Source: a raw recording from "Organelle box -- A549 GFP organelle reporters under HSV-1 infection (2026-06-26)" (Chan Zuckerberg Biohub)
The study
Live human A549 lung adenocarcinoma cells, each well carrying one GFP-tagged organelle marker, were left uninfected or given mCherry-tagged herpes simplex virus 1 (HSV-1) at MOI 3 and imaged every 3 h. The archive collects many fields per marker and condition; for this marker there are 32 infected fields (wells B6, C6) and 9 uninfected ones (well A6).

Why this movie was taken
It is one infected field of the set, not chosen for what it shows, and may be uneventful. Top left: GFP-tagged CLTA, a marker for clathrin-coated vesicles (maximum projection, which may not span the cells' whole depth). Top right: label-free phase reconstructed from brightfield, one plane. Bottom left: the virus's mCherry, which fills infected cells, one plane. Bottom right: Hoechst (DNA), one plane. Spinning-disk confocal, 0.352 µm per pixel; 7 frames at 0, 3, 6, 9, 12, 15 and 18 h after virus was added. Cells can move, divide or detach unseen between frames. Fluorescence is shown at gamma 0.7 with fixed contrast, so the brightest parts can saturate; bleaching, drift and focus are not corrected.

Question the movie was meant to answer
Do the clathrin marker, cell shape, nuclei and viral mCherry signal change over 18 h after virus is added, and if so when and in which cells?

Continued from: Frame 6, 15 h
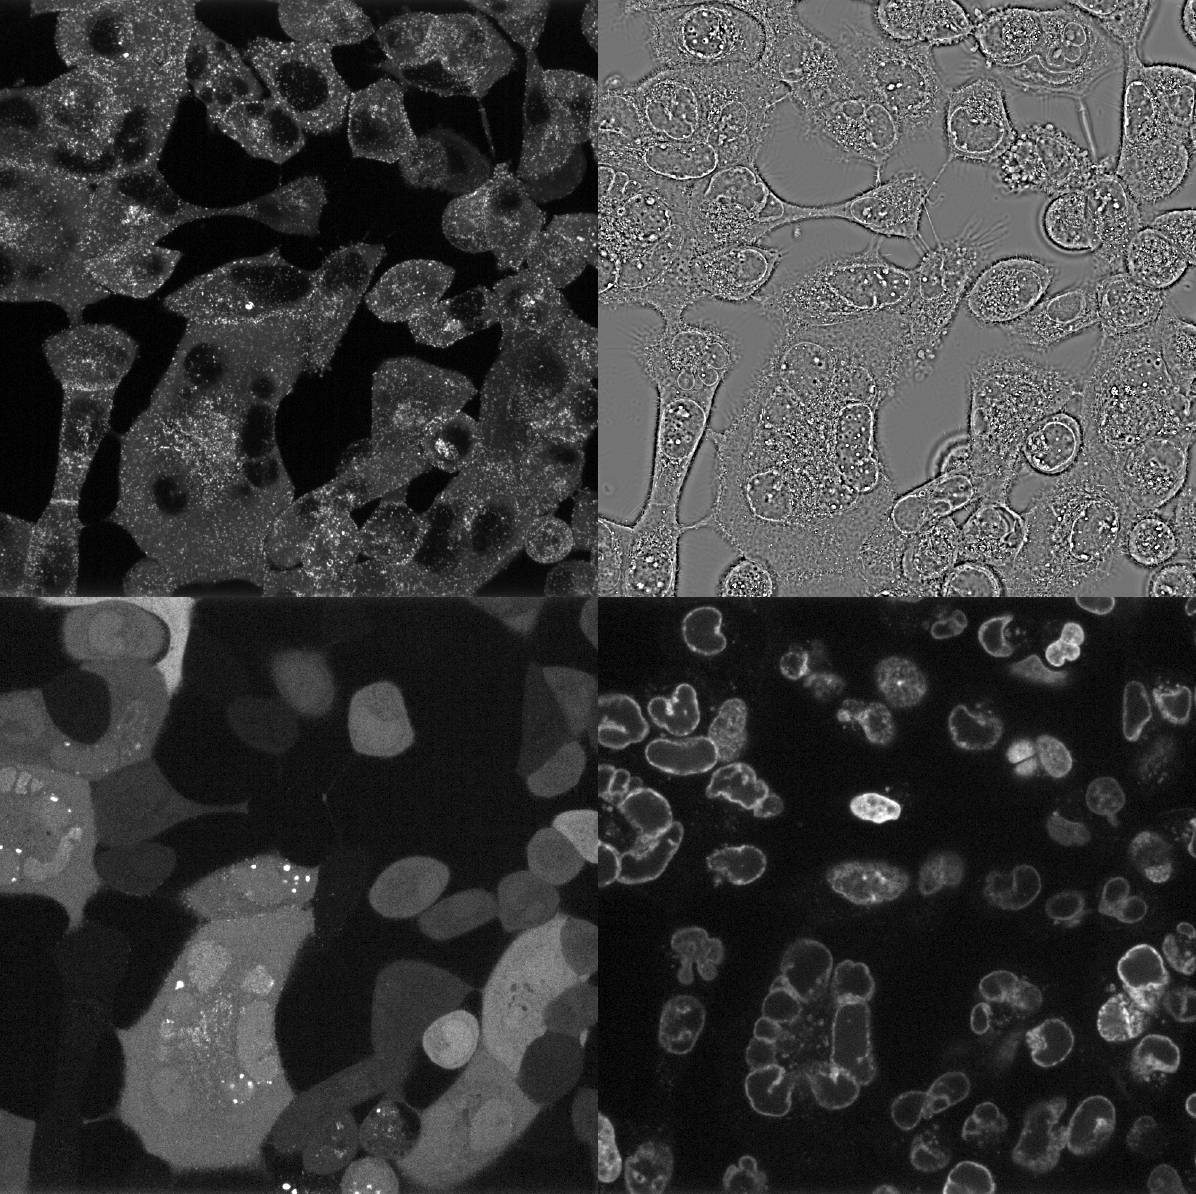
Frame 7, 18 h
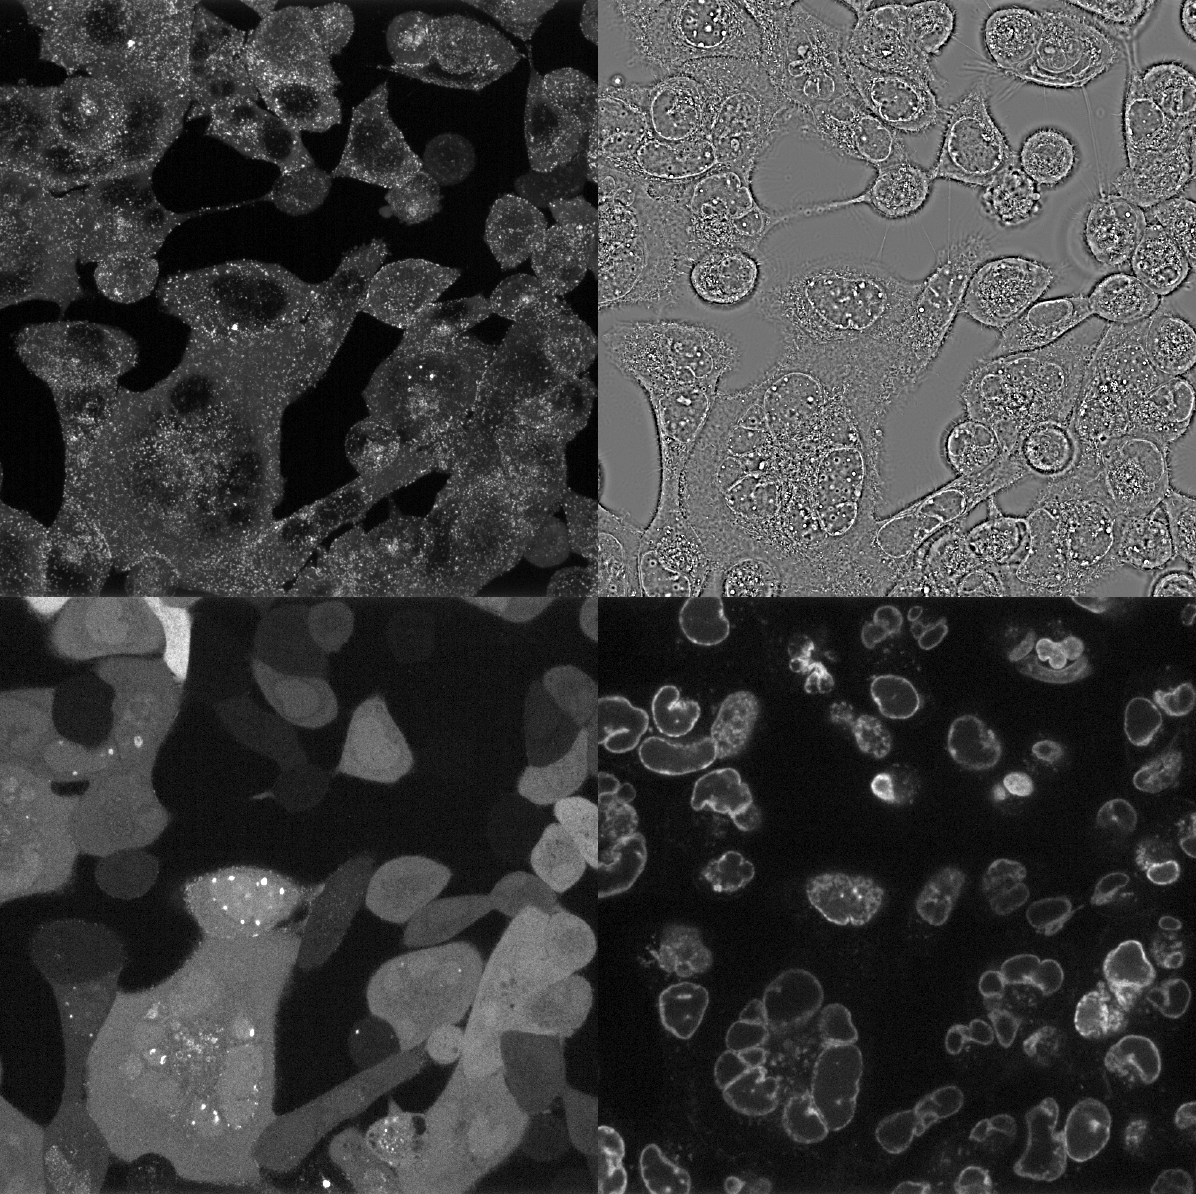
Viral expression is still recruiting late cells. Tapered cells almost negative at 15 h, and the spindle-shaped one beside the central syncytium, now carry weak mCherry; a multinucleate neighbour on the other side has brightened sharply. Delayed primary infection or early spread could each explain this. In the left-hand group, a previously dimmer cell now nearly matches the one above it, so a further fusion is possible, but equal expression is too.

In the syncytium, swollen hollow nuclei still ring the mCherry granules and a CLTA field that now looks looser; the ring itself is about as wide as at 15 h. The cell above is now at least as bright as the syncytium. Its excess is greatest over its nucleus, and mCherry grades smoothly into the syncytium where a sharp step stood at 12 h. With its line of CLTA puncta also broken up, the two may be joining, although independent expression and overlap remain possible. The syncytium's nuclear mCherry excess has weakened, through redistribution or focus.

A weakly positive process-bearing cell has rounded around compact chromatin, and a negative blebbed cell is similarly condensed; both may be dying. CLTA puncta persist throughout, so clathrin coats probably still assemble late in infection, while bright compact clusters have become few, a loss not seen in uninfected cells.

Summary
HSV-1 expresses its genes and replicates its DNA in the nucleus, then takes its envelope from trans-Golgi or endosomal membranes, where clathrin also sorts cargo. At 0 h, the A549 sheet was nearly confluent, with CLTA puncta and many compact juxtanuclear clusters. By 3 h cells were retracting, before any mCherry was visible. At 6 h two cells showed viral expression and hollowed nuclei; by 9 h at least ten did express, and the sheet had become islands. From 9 to 18 h mCherry brightened and appeared in later cells, while chromatin moved to the rim of many nuclei, probably displaced by replication compartments (PMC6832731). A broad multinucleate cell, perhaps itself formed by fusion between 6 and 9 h, probably fused with one neighbour by 12 h and another by 15 h; one wide, loose CLTA field came to lie inside a ring of about ten nuclei. By 18 h a few cells were rounded and condensed, possibly dying. CLTA puncta persisted, so coat assembly probably continued, although endocytosis itself was not measured.

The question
Yes, with limits on cause. mCherry is absent at 0 and 3 h, faint in two cells at 6 h, in roughly a third of the cell area at 9 h and nearly 90% at 18 h, very unevenly. Nuclei hollow in the first positive cells at 6 h and in many by 15 h. Cell shape changes from 3 h, in reporter-negative cells too: bare area grows from about 2% to 26%, and two other infected fields in wells B6 and C6 open as well. Three uninfected fields instead closed, from 37–50% bare to 8% or less, with no mCherry. Clathrin puncta persist, but bright compact clusters fall from about 28 to 9 in this field, similarly in the other infected fields, and hold at about 25–35 in the uninfected ones. One infected cell kept a compact cluster at 15 h. Infection is therefore the likely cause of both changes, but the uninfected fields come from one well, began sparser and received no mock inoculum, and focus and bleaching are uncorrected.

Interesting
1. The syncytium's CLTA field, mCherry granules and small extranuclear Hoechst specks share its centre at 15 and 18 h. Similar Hoechst specks lie beside nuclei at 0 h and in uninfected cells, so they are not viral in origin and may be lysosomal or other organelle-bound dye. Pooled Golgi membranes could still form a common assembly site there, or the centre could be degradative. Co-location is fairly clear; function is a guess. Stain TGN46, LAMP1, capsid and gD, and depolymerise microtubules.

2. Fusion may continue into the cell above the syncytium. Its border carried a threefold mCherry step at 12 h and only a smooth gradient at 18 h. Its large nucleus showed rimmed chromatin at 12 h but looked patchy at 15 and 18 h, which a shifted focal plane could produce. Moderate to low confidence. Image a membrane marker in z-stacks, or bleach one cell and watch for refilling.

3. Retraction precedes detectable mCherry, and uninfected fields do not show it. Virus entry, early gene products or the inoculum could cause it. The timing is clear, the cause uncertain. Compare mock inoculum at matched density and UV-inactivated virus at shorter intervals.

